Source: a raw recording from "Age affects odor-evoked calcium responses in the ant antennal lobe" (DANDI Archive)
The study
The authors image odour-evoked calcium signals in the antennal lobe of living clonal raider ants (Ooceraea biroi) and ask whether odour coding differs between young, nurse-like workers (about two weeks old) and older, forager-like workers (about two months old). Ants receive five general odorants, two alarm pheromones or paraffin oil solvent.

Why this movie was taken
It is one recording of many, not chosen for what it shows. A 60-day-old worker receives 48% ethylpyrazine, a general odorant, triggered from 2.4 to 7.4 s. GCaMP6s (ObirOrco-QF2, 15xQUAS-GCaMP6s) reports calcium in Orco-positive olfactory sensory axons in the glomeruli. Right antennal lobe, two-photon; up is lateral, right anterior, though the picture may be rotated or mirrored. Top row: mean of 4 planes 25-70 µm deep; bottom: 4 planes 85-130 µm deep; glomeruli outside these are missed. Left: fluorescence, contrast set separately per row. Right: change from the first 3 volumes (dark grey none, brighter a rise, black a fall). 40 volumes, 1.21 s apart, 0-47.18 s; 0.385 µm per pixel. Aligned in x and y only: depth shifts can cause flicker or mottling, and bleaching slow dimming.

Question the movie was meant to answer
Does calcium change in the antennal lobe around the odour, and if so where, when and for how long?

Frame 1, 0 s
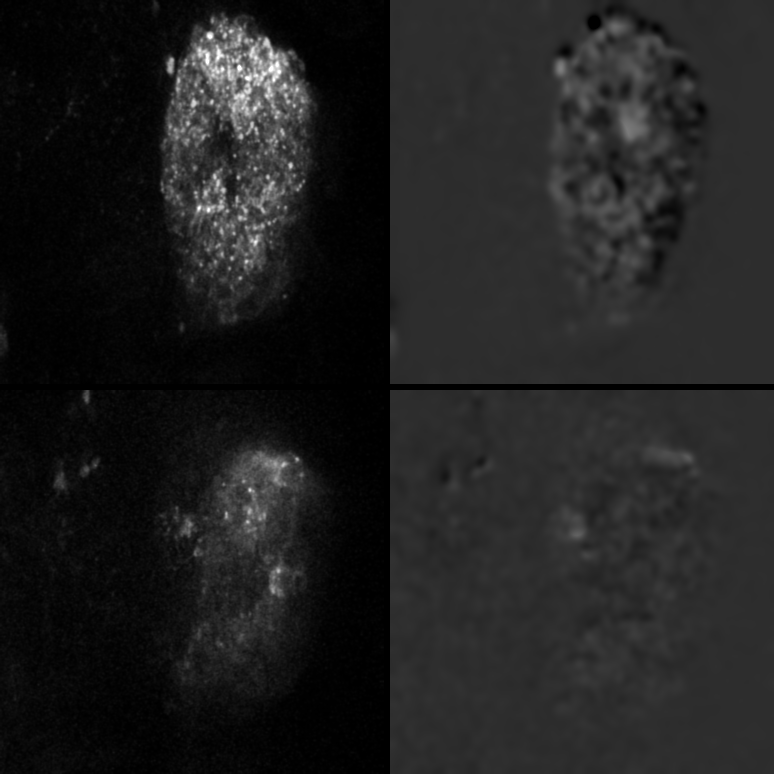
Orco-positive sensory neurons in the ant's antenna send axons into the antennal lobe, where they meet local interneurons and projection neurons in glomeruli. From other work, each sensory neuron generally uses one tuned odorant receptor with the co-receptor Orco, and neurons sharing a receptor converge on the same glomerulus; clonal raider ants have about 500. An odour that opens these channels makes the neurons fire, and calcium enters their axon terminals and triggers transmitter release. GCaMP6s sits only in these axons, so it reports the input to the lobe, not the output. The experiment asks which glomeruli ethylpyrazine recruits in this older worker, and for how long.

No odour has been triggered yet, and the lobe appears to be at rest. Resting GCaMP6s fills the superficial neuropil with fine puncta, probably axon branches and terminals; deeper terminals look dimmer and blurrier, partly through light scatter, with a few compact clusters. The superficial change map mixes small rises and falls, as depth jitter across puncta would produce. One soft central superficial patch and two faint deep ones, at the lateral edge and beside the lobe, sit slightly above baseline; they could be spontaneous activity or movement. Since this volume is part of the baseline, they cannot be odour responses.

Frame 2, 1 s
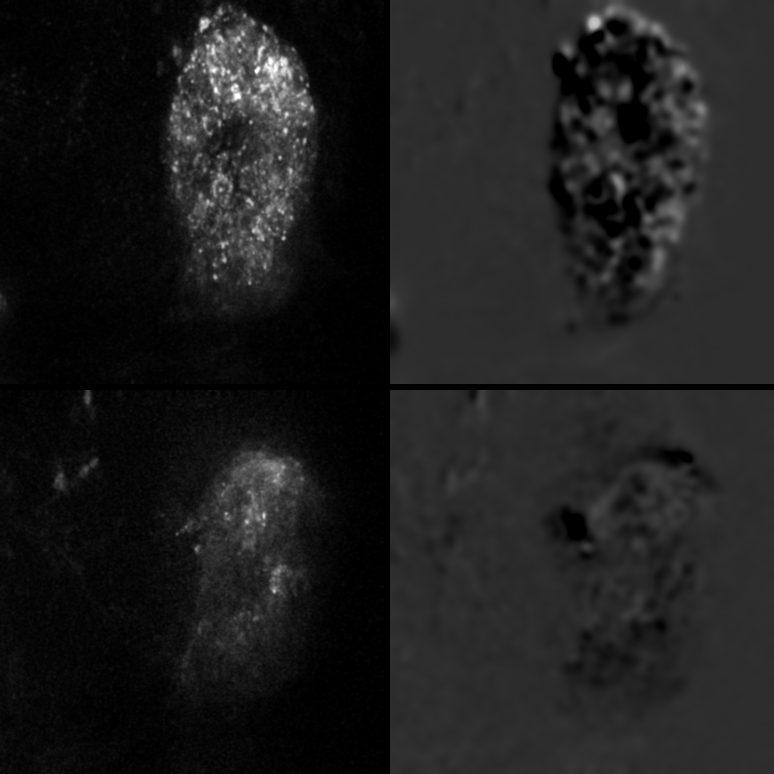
The sensory axons are still unstimulated, with odour more than a second away, and most of this change probably comes from the brain moving rather than from calcium. The superficial lobe's outline shifts and its puncta are replaced by a different set, including a small ring that may be terminals around the rim of a glomerulus. Rises and falls lie side by side across the neuropil, as expected if a new optical slice of the axon arbor has come into view. In a living ant, muscle contraction, gut movement or haemolymph pumping could push the brain in depth.

All three patches that were above baseline at 0 s now fall below it, and the deep cluster beside the lobe has nearly vanished from the fluorescence. Their joint reversal with the displacement makes movement likelier than spontaneous firing, though brief activity in one cluster remains possible. The falls do not show inhibition, because the baseline includes the brighter first volume. A convincing odour response must outlast and exceed these swings.

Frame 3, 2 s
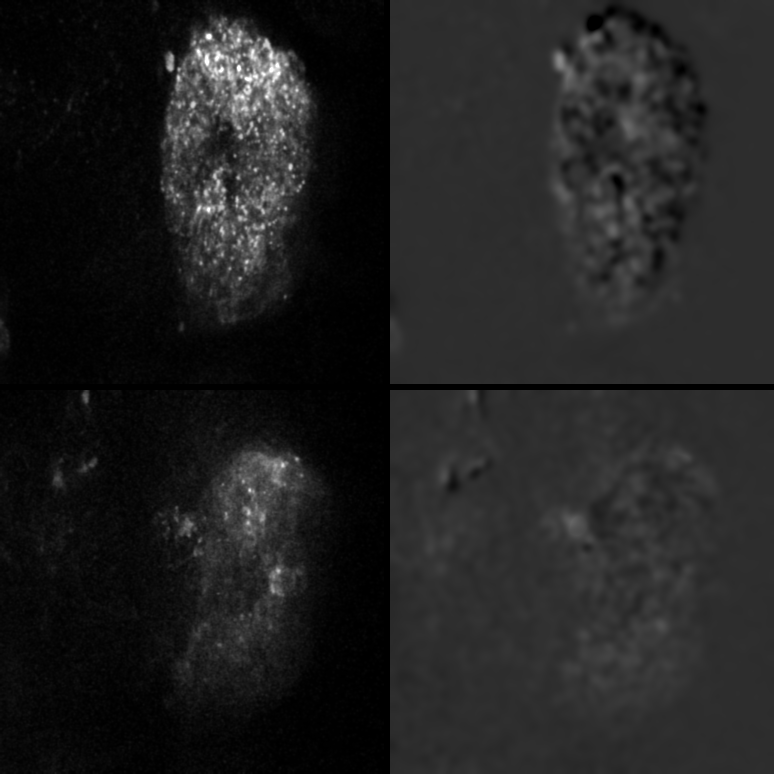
The sensory axons still show no recognisable odour response, and the brain is settling back towards its position at 0 s. The trigger falls at about the time of this volume, but vapour must still reach the antenna, open receptor channels and drive spikes before calcium builds up in the terminals.

The deep cluster beside the posterior edge of the lobe is back as a group of fine terminals or branches, while the compact cluster inside the deep lobe barely changes. The superficial neuropil shows nearly the same puncta as at 0 s: the small ring is gone, the lateral rim has drawn inward, and a small bright body just outside the posterior edge is back in view. Such a close return to the first optical section confirms that the 1 s pattern came from movement. Remaining rises and falls are interleaved but weaker, although a brief burst in the outside cluster is not excluded.

This volume completes the baseline, which therefore averages different brain positions. Later changes in the superficial lobe or that cluster need particular caution.

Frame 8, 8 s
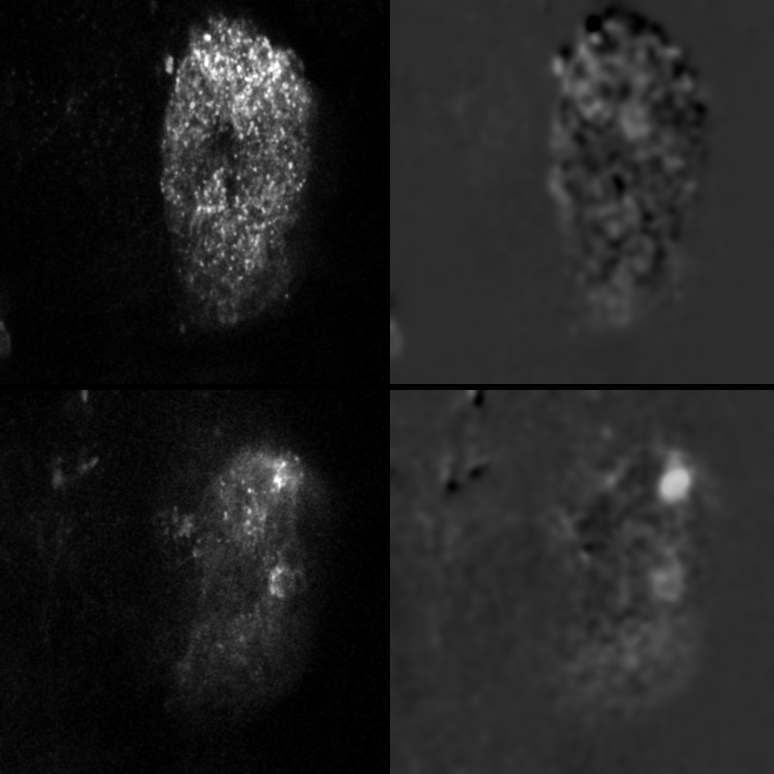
The sensory neurons now respond: calcium builds up in a compact group of terminals at the anterolateral edge of the deep lobe, probably one glomerulus or a few adjoining ones. A faint rise there at about 6 s becomes distinct by 7 s and stronger by 8 s, while most of the lobe shows no comparable response. Surrounding deep terminals and the cluster outside the lobe hold their positions, so local calcium entry explains this far better than movement. Such restricted input fits a receptor type sensitive to ethylpyrazine at this concentration.

Terminals further medially along the anterior edge follow more weakly, clear only at 8 s; they may belong to a second, less sensitive glomerulus, though one volume is thin evidence. The medial haze and superficial mottling began earlier and remain ambiguous.

Onset lags the trigger by over 3 s, probably mainly vapour transit. The rise beyond 7.4 s could reflect lingering odour, continued firing and slow GCaMP6s kinetics.

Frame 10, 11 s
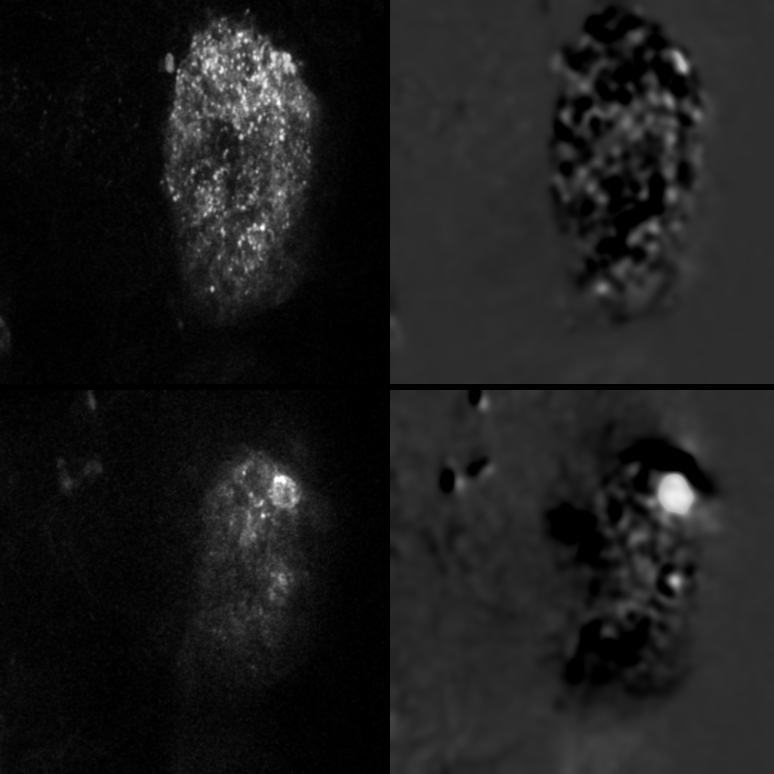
The receptor neurons serving the anterolateral deep glomerulus go on loading their terminals with calcium after the trigger ends. Their rise grows from about 115% above baseline at 8 s to about 145% at 10 s while neighbouring axons hold position, so this is continued build-up and not merely slow clearance. Vapour still arriving at the antenna or continued firing would explain it, with slow GCaMP6s kinetics adding some lag. The more medial anterior terminals also strengthen, from roughly 35% to 50%, supporting a weaker second input.

At 11 s the brain probably shifts in depth, as at 1 s but with a different section in view: superficial puncta are replaced, and the cluster beyond the posterior edge disappears again. The strongly responding terminals now form a rounded body with a bright rim, about 10 µm across, which fits a section through a single glomerulus whose axons branch mainly near its surface. Its rise began before the shift and survives it, so calcium remains the best explanation, but its strength cannot be compared with 10 s. The second site keeps only a small rise flanked by falls, and the broad falls elsewhere are not evidence of inhibition.

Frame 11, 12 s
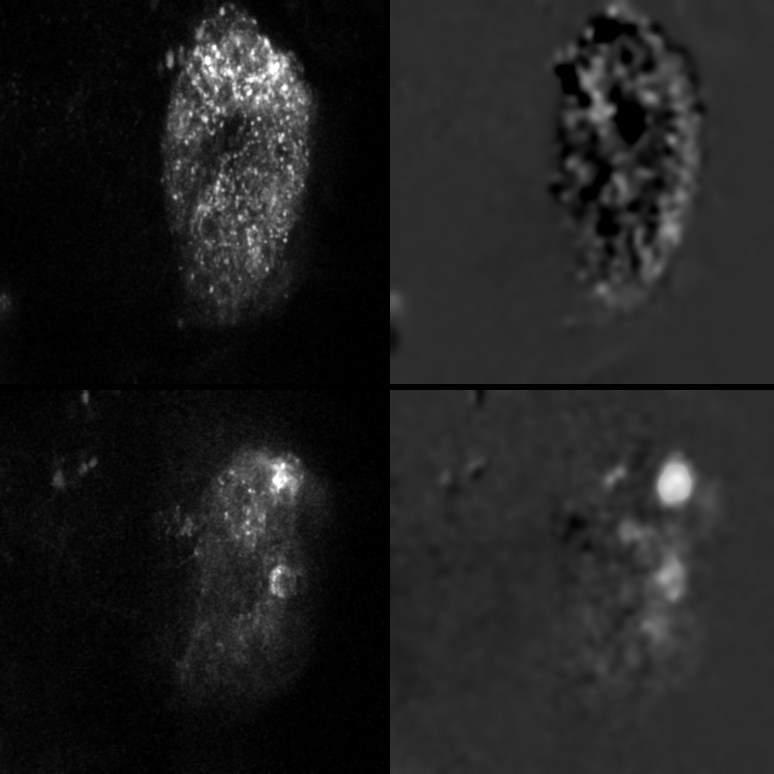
The receptor neurons of the anterolateral deep glomerulus have gained still more calcium almost 5 s after the trigger ends, and a second input is now clearer. The deep brain has largely returned to its baseline position: the cluster beyond the posterior edge reappears and the broad falls of 11 s almost vanish within one volume, which supports movement rather than inhibition. With the section again like that at 10 s, the strong rise has grown from about 145% to nearly 200% above baseline, so drive to these terminals, or vapour at the antenna, has outlasted the trigger. Its terminals now look like a compact clump instead of a ring because a different section is in view.

Further medially along the anterior edge, the weaker site strengthens to about 60%. Its terminals form a partial ring, brightest posteriorly, that was already visible at rest, probably the rim of a second glomerulus with less sensitive or fewer responding axons. Fainter rises between the two sites and medial to the second could be additional weak inputs or residual displacement. Superficial axons show more rises along the anterior edge, but adjacent falls and changed puncta leave a response there unproven.

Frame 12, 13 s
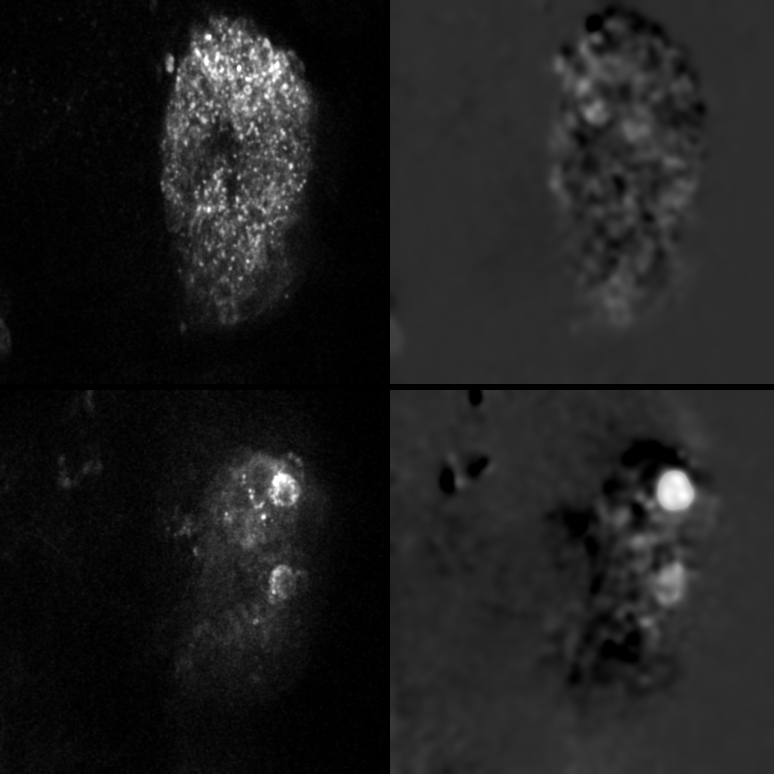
The receptor neurons of both anterior deep glomeruli still hold raised calcium nearly 6 s after the trigger ends, and this persists through another probable depth shift. The cluster beyond the posterior edge dims and changes shape, while falls reappear along the lateral cap and in the medial neuropil, so these falls again look like displacement rather than inhibition.

The strongly responding terminals form a rounded body with a bright rim again, as at 11 s, and the more medial site now shows a fuller rim too. This strengthens the reading of two separate glomeruli with axons concentrated near their surfaces. The medial site kept only a small rise during the 11 s shift but stands out clearly now; its input may have grown slowly, though the optical section may differ.

The rises along the superficial anterior edge have largely faded and the haze medial to the second site has broken up, so neither supports a further input.

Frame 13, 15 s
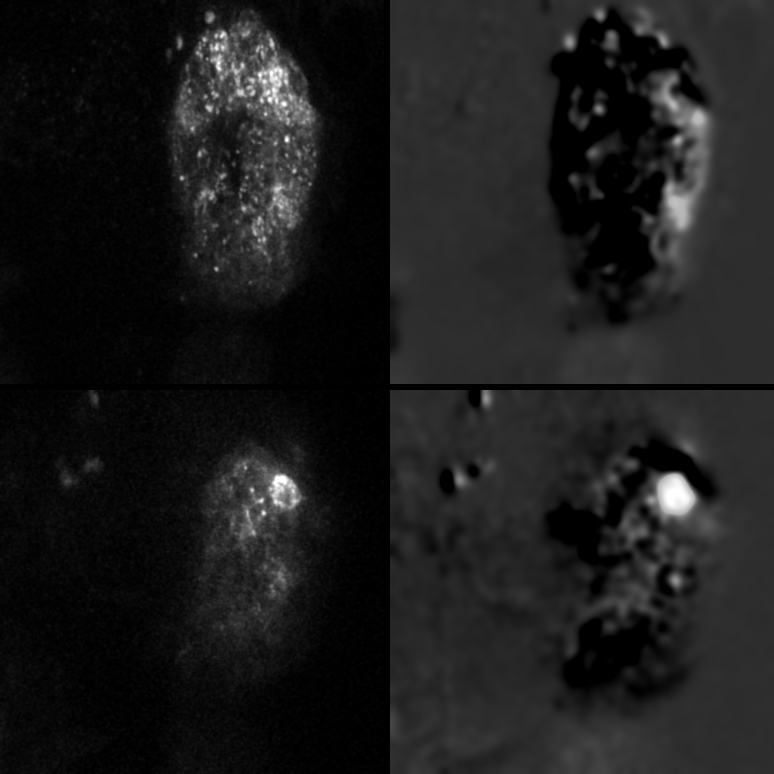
The receptor neurons of the strongest anterolateral glomerulus still hold raised calcium about 7 s after the trigger ends, while the rest of the lobe is probably displaced again, the superficial part more than at 11 s. Superficial axons show falls across the posterior and central neuropil and a band of rises along the anterior margin. The lobe's posterior edge moves anteriorly, its medial end retracts and its puncta are almost entirely replaced, so the band probably marks axons carried into new positions rather than a late odour response. Paired falls and rises at a structure beyond the posterior edge point the same way.

The strong glomerulus keeps its bright rim through this shift. The second glomerulus loses its rim within one volume, leaving scattered terminals and a small rise ringed by falls. Its axons have probably left the imaged planes, although some calcium decay is possible. This loss does not undo its earlier growth, which was already visible between 8 and 12 s while the deep lobe kept a similar section.

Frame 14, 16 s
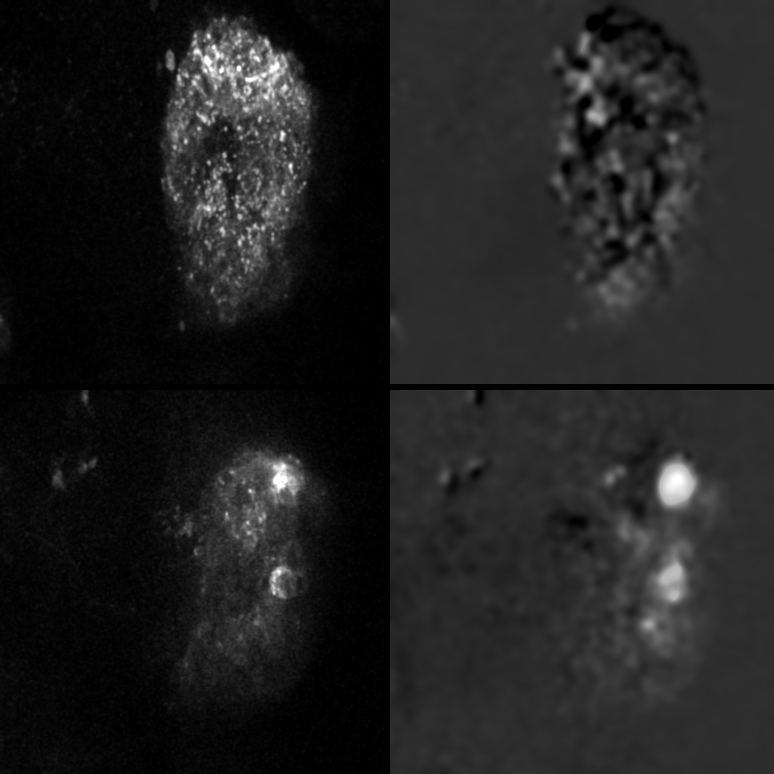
The receptor neurons of both anterior deep glomeruli have kept gaining calcium, now about 8 s after the trigger ends. As the brain springs back to a section like that at 12 s, the strongest rise has grown from about 200% to nearly 240% above baseline and the second from about 60% to nearly 90%. Odour reaching the antenna late and lingering there, or firing that outlasts it, would produce such a slow climb; clearance from a brief burst would give a fall.

The broad deep falls almost vanish within one volume, and the second glomerulus regains a rim of bright terminals, stronger on its posterior side. Its axons had therefore most likely left the imaged planes at 15 s, so the calcium decay I allowed for then now looks unlikely. The strongest glomerulus again appears as a compact clump, as at 12 s.

A weaker rise returns just medial to the second glomerulus. Its reappearance keeps a faint third input possible, though displacement could also produce it. Superficial axons lose the anterior band of rises and return to finely mixed rises and falls, so movement, not a late odour response, made that band.

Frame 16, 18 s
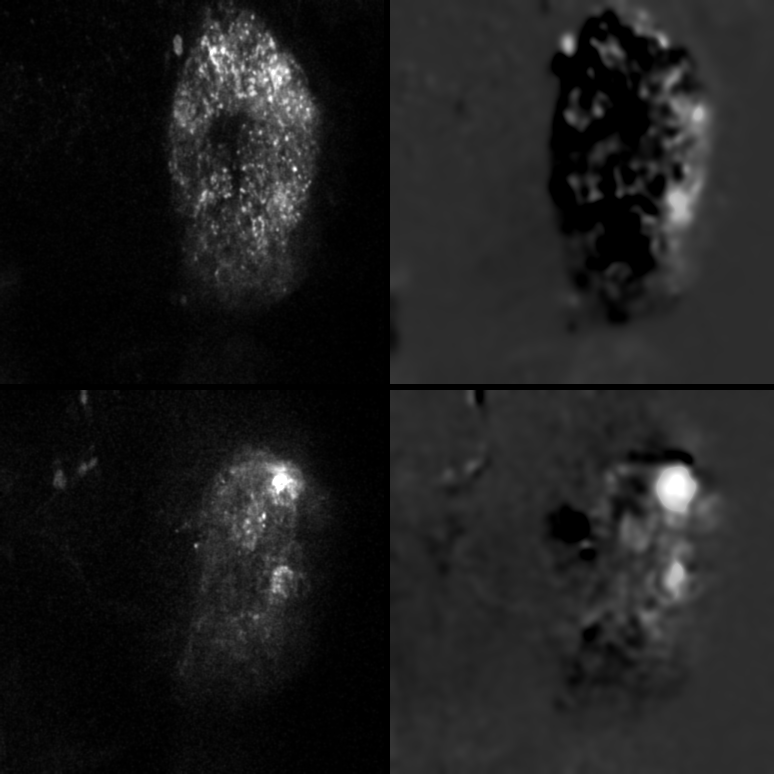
The receptor neurons of both anterior deep glomeruli still hold raised calcium almost 11 s after the trigger ends, even though the brain lurches again. At 17 s the lobe lies close to its baseline position, and both glomeruli look much as they did at 16 s, with no clear decay. In other neurons, GCaMP6s signals usually fade within a few seconds of brief activity, so slow sensor kinetics alone is an unlikely cause; lingering vapour or continued firing probably sustains the input.

At 18 s superficial axons shift abruptly: falls cover the posterior and central neuropil, rises line the anterior margin, and the deep cluster beyond the posterior edge disappears. These again fit displacement, not inhibition or a late superficial response. The strongest glomerulus stays a compact clump instead of showing its rim, so this section differs from that at 15 s. The second keeps a partial rim and a narrower rise. The possible third input, still present at 17 s, dissolves into mottling and remains unproven.

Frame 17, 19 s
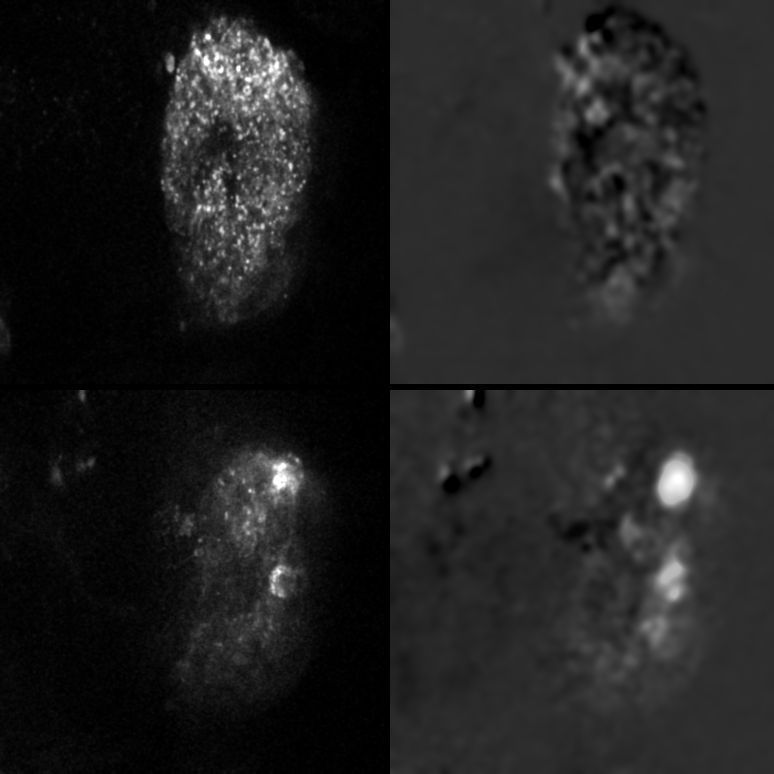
The receptor neurons of both anterior deep glomeruli keep raised calcium about 12 s after the trigger ends, as the brain springs back from another displacement. Within one volume, superficial axons lose their broad falls and anterior rises, and the deep cluster beyond the posterior edge faintly reappears. A chemical response would be unlikely to reverse so fast across so many receptor types, so movement again explains the 18 s pattern.

The second glomerulus now shows a nearly complete rim, brightest posteriorly, and its rise widens again, so its narrowing at 18 s reflected the section, not calcium decay. The strongest one remains a bright clump. Both rises match those at 16 s, so the climb after the trigger has levelled off.

Just medial to the second, the weak rise returns. It has now reappeared after two separate shifts, which makes a faint third input more plausible, although no distinct glomerulus is visible there and a consistent offset from the mixed baseline could mimic it. The soft rise at the superficial lobe's medial end has been present in the settled volumes since about 2 s, before any odour response, so it is probably such an offset.

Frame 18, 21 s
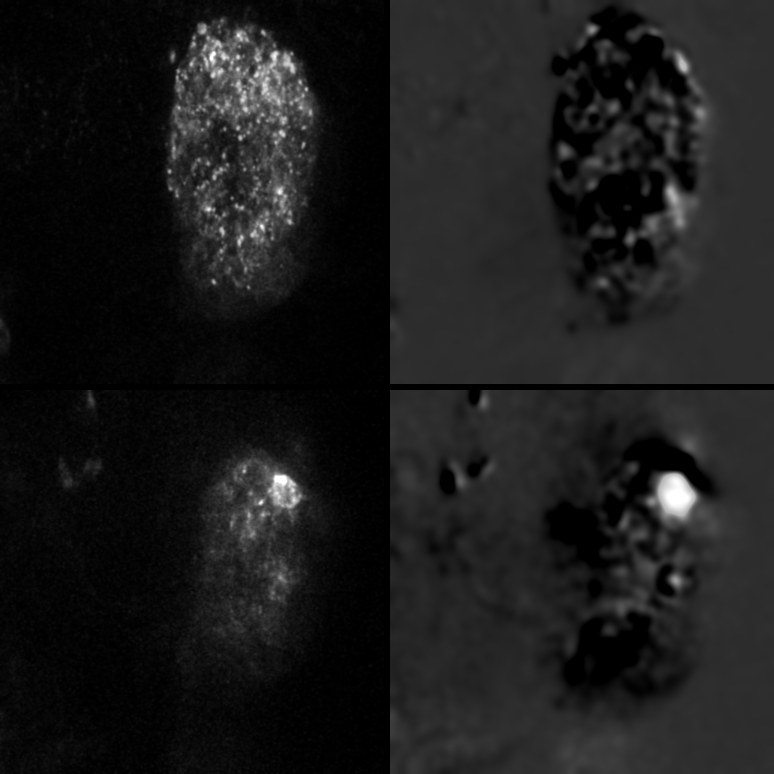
The receptor neurons of the strongest anterolateral glomerulus still hold raised calcium about 13 s after the trigger ends, while the brain is displaced again, much as at 15 s. The glomerulus lies slightly more medially and once more shows a rounded body with a bright rim. This form has now accompanied several shifts, probably because the brain returns to similar positions.

The second glomerulus loses its nearly complete rim within one volume, leaving scattered terminals and a small rise beside a fall. Decay of the odour response alone should bring its axons back to resting fluorescence, not below it, so much of this loss probably reflects axons leaving the imaged planes.

Falls along the lateral cap, in the medial neuropil and at the vanished cluster beyond the posterior edge also fit displacement, as do the broad superficial falls with patchy anterior rises. They are not evidence of inhibition. The possible third input disappears into this mottling and remains unproven.

